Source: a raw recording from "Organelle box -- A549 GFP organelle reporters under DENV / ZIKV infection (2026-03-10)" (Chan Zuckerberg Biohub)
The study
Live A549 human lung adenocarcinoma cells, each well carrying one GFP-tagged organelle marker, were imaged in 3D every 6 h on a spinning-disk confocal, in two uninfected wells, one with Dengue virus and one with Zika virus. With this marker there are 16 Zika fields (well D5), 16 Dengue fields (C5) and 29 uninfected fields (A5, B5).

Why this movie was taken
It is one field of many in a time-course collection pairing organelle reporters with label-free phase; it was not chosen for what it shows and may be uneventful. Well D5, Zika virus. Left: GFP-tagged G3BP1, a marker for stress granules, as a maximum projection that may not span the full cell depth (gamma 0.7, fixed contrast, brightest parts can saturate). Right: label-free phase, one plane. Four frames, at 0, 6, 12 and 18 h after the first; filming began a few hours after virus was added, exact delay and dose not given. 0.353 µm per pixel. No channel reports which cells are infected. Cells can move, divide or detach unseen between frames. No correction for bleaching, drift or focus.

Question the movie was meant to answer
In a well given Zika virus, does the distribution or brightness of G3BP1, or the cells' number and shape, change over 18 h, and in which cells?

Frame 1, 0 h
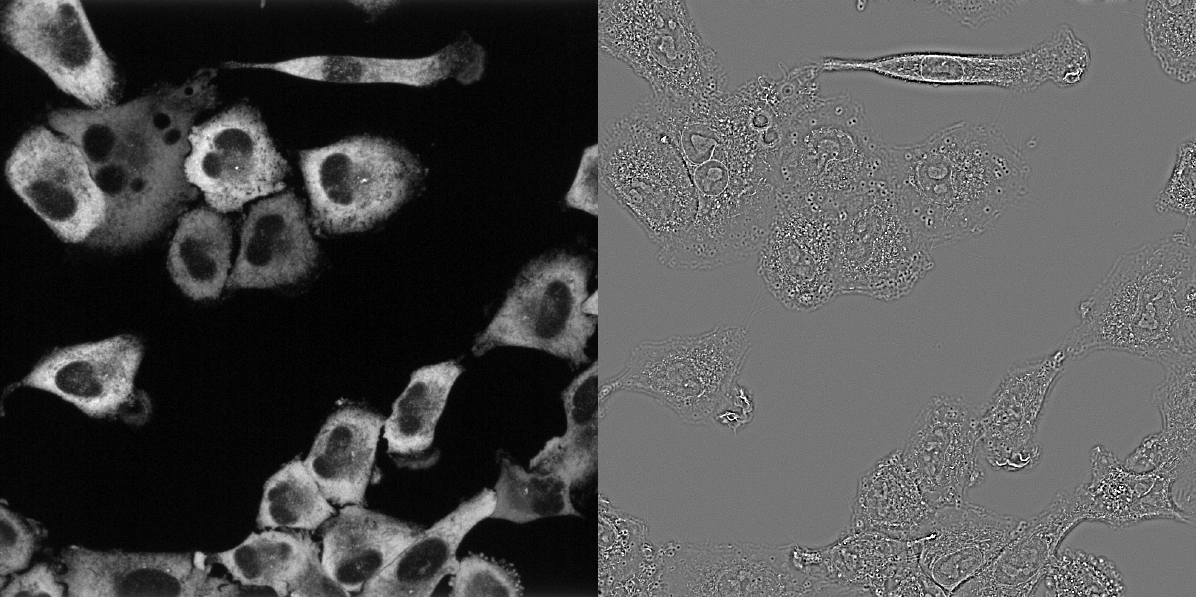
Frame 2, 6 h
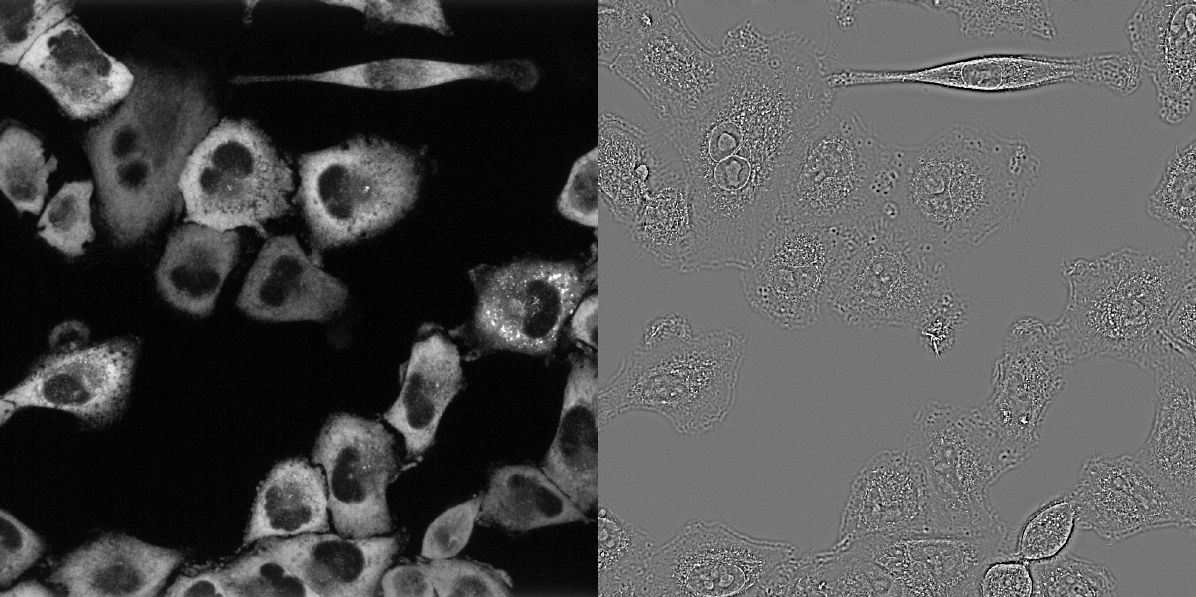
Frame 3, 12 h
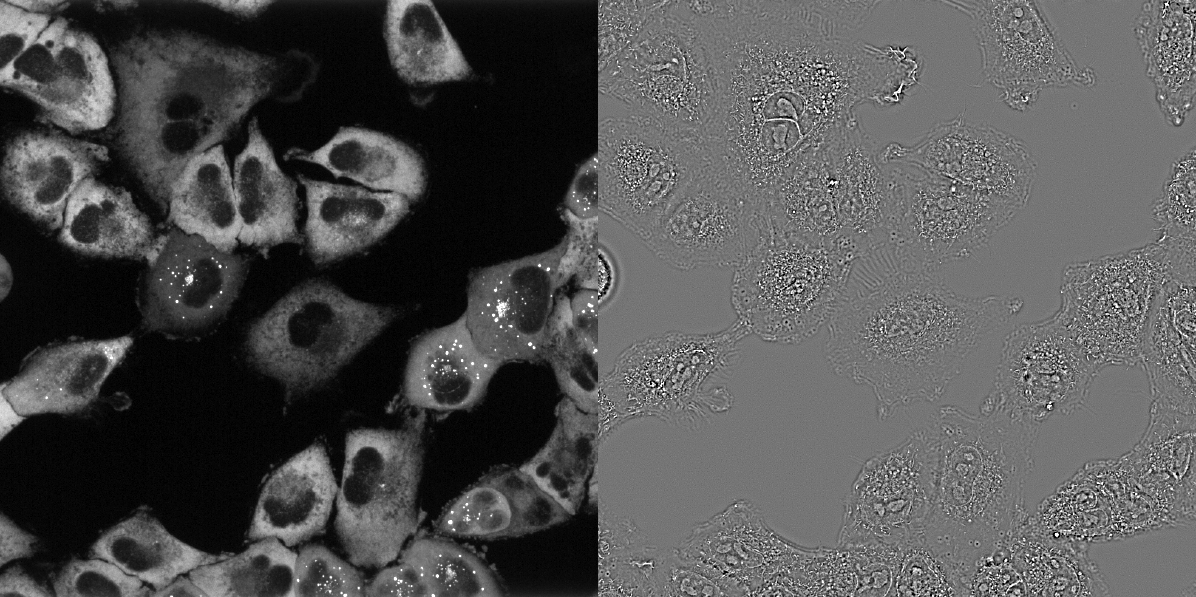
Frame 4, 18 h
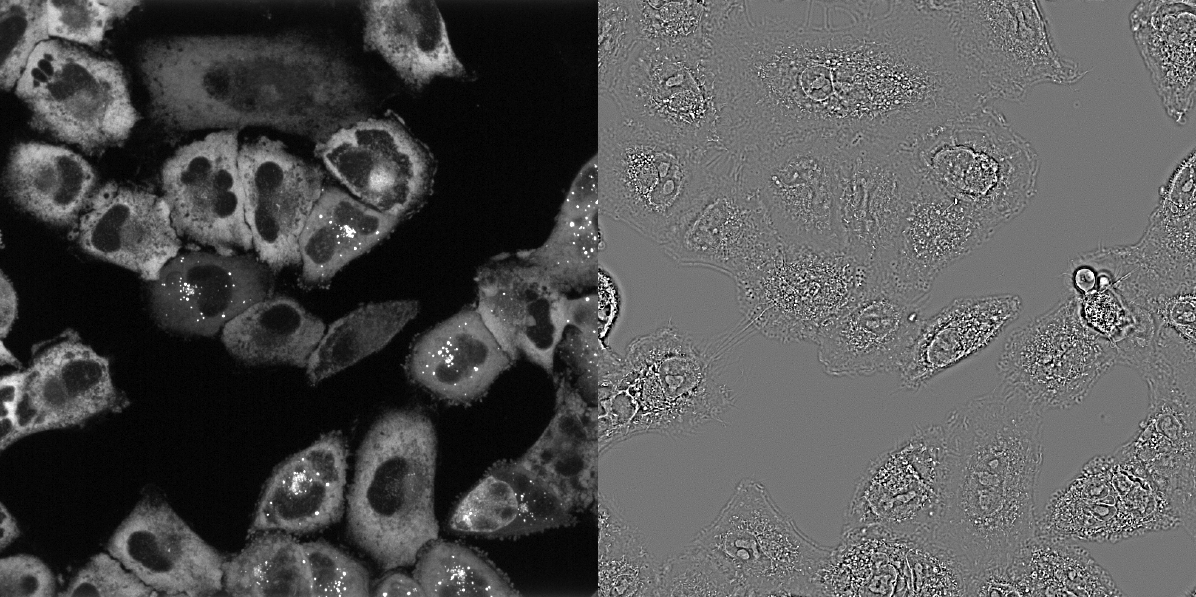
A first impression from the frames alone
Foci-free cells have a rounded juxtanuclear zone of reduced G3BP1, cupped by an indented nucleus. At 12 and 18 h several bright cells that never form foci have crescent or kidney-shaped nuclei. Each nucleus curves around a rounded, intermediate-grey cytoplasmic patch that holds less G3BP1 than the surrounding cytosol. The notes treat these cells only as 'dispersed'. In other cells, Zika gathers remodelled ER into a perinuclear replication zone that can indent the nucleus. These may therefore be infected cells in which granule assembly is restrained, and the foci-bearing cells may be the exceptions. A Golgi or centrosomal region is a strong alternative, and some nuclei were already lobed at 0 h, so the infection reading is a guess.

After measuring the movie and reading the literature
G3BP1-poor pocket beside nuclei in flavivirus wells
In the fields checked, 25 of 43 granule-free cell views from the Zika well and 18 of 39 from the dengue well, against 3 of 66 uninfected, showed a rounded G3BP1-poor pocket beside the nucleus, probably the viruses' known replication compartment, although no marker shows which cells were infected.

What cannot be settled comes first. No channel marks virus, ER or Golgi, the z-stacks are not available, and each virus has one well. That the pocket is viral is therefore inference.

The observation itself holds. In 3 of 3 named granule-free cells of the Zika field, at 12 and 18 h, a rounded patch beside the nucleus holds 0.36-0.59 of surrounding G3BP1, against 0.14-0.27 in the nucleus, with a bounded edge. One cell shows a smooth core ringed by granules in phase, one a granular cluster, one no clear counterpart. The nucleus was not scored as cupping in one of five coded views of these cells, and one cell had its patch by 6 h.

Lobed nuclei and vague dim patches are normal in uninfected cells, so I scored discrete rounded zones in coded, shuffled crops of granule-free cells. At 12-18 h they occurred in 3/66 uninfected, 25/43 Zika and 18/39 Dengue views, over two sets. At 18 h alone the counts are 3/34, 13/21 and 8/17. Without the named cells, Zika is 20/38.

Several results go against the reading. At 0-6 h the wells do not differ (3/13, 3/12, 2/7), and the rise with time is not significant in either virus (p=0.055, 0.45). In the second set, zone plus cup did not reach significance for Zika (p=0.08), and vague patches were not specific. Two automatic measures gave no difference or one in the opposite direction; the second failed its check against zones visible by eye. I had also seen the fields before scoring. Projection could turn a deep organelle or overhang into a grey patch, but it applies equally to all wells.

The best explanation is the known replication compartment. Zika and dengue gather ER beside the nucleus at the centrosome and Golgi, and the nucleus becomes bean-shaped (PMC8699624). In A549, Zika vesicles cluster on one side of the nucleus, and only about 30% of West Nile-infected cells formed G3BP1 granules by 24 h (PMC13288479). Packed membrane displacing cytosol would lower diffuse G3BP1. An enlarged Golgi pole would look the same.

That granule assembly is restrained in these cells, and that foci-bearing cells are exceptions, is untested: foci-bearing cells were not scored, and a granule-free cell may simply be earlier in infection.

What may be new is small: diffuse G3BP1 seeming to show this compartment in negative in live granule-free cells, which nine searches did not find in print.

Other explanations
(1) Ordinary Golgi/centrosome region with naturally lobed nuclei. For: uninfected cells often show lobed nuclei (30% with solidity <0.9, against 42% Zika and 64% Dengue), a vague patch and a bright juxtanuclear speck; 6/79 clear zones; equal rates at 0-6 h; 'any patch' not different in set 2. Against: discrete zones 3/66 against 25/43 and 18/39 late. About 15% as sole cause. (2) Infection-linked Golgi swelling, organelle clustering or aggresome without replication membranes. For: aggresome-like clustering reported in ZIKV-infected A549. Against: there it contains the replication vesicles, so it overlaps with the main explanation. About 10%. (3) Well effect (density, clone, focus) or scorer bias. For: one well per virus; I saw the full fields first; one scorer; automatic metrics failed. Against: two uninfected wells agree, both viruses agree, new masked and rotated crops repeat it. About 8%. (4) Projection or excerpting. The projection may not span the cell and could blur a deep organelle, nuclear overhang or local thinning into a grey patch, so depth of exclusion is unknown; this applies to all wells equally and so does not readily give the difference. Crops were coded and random, not hand-picked, but detections depended on dark nuclei and some crops were excluded. About 2% as sole cause.

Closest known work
Nearest: PMC8699624 (opened by passages). Same: one compact juxtanuclear compartment for ZIKV and DENV2, associated with centrosome and Golgi, nucleus 'typically distorted into a concave bean-like shape' (text points to Figure 1a-e,h). Differs: SNB19 cells, ER and viral staining, slower dengue (48 h), no G3BP1 in the passages read. Left as new: only the negative image in diffuse G3BP1, in live granule-free A549 cells. Others: PMC13288479 (opened by passages): asymmetric ZIKV/WNV vesicles at the MTOC in A549; granules in about 30% of WNV-infected cells at 24 h, so granule-free infected cells are expected; no G3BP1-poor zone found in the passages. PMC10754076 (opened by passages): perinuclear ER clusters with dsRNA, 50-300 µm². PMC13517270 (opened by passages): NS3 alone makes a similar structure. PMC6613768 (opened by passages): ZIKV restricts and redistributes stress-granule proteins; no G3BP1-poor zone in the passages. PMC7381349 (opened by passages): ZIKV organelle changes, nothing on nuclear denting in the passages. PMC10653888 (abstract only) and PMC8435300 (abstract only): ISR in DENV/ZIKV; ZIKV factories by EM.

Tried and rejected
(a) Automatic ring deficit, zone area and nuclear solidity. Late granule-free Zika vs uninfected: p=0.45 solidity, 0.10 deficit, 0.74 area: no difference. Dengue vs uninfected: deficit p=0.046 in the opposite direction (shallower in Dengue), zone area 394 vs 617 px (p=0.09, smaller), solidity 0.89 vs 0.91 (p=0.07). These values take in cell edges and thin periphery, so I do not count them as absence, but they do not support my reading. (b) Enclosed-basin metric: Zika area smaller than uninfected (338 vs 485 px, p=0.002, opposite direction), depth not different (p=0.38); Dengue neither (p=0.33, 0.71). It failed its control: AUC 0.44 (area) and 0.62 (depth) against visual scores, so it cannot see zones plain by eye. (c) Nuclear lobing alone as a sign of infection: common in uninfected cells. (d) Vague patches as the finding: not specific (set 2). (e) A rise with time: not significant. (f) Crops on background, foci-bearing, mitotic or edge detections were dropped before decoding (14 of 120 and 8 of 82). Limits: one scorer who had seen the fields; repeats of a cell at 12 and 18 h within the pooled counts; foci-bearing cells not scored for zones.

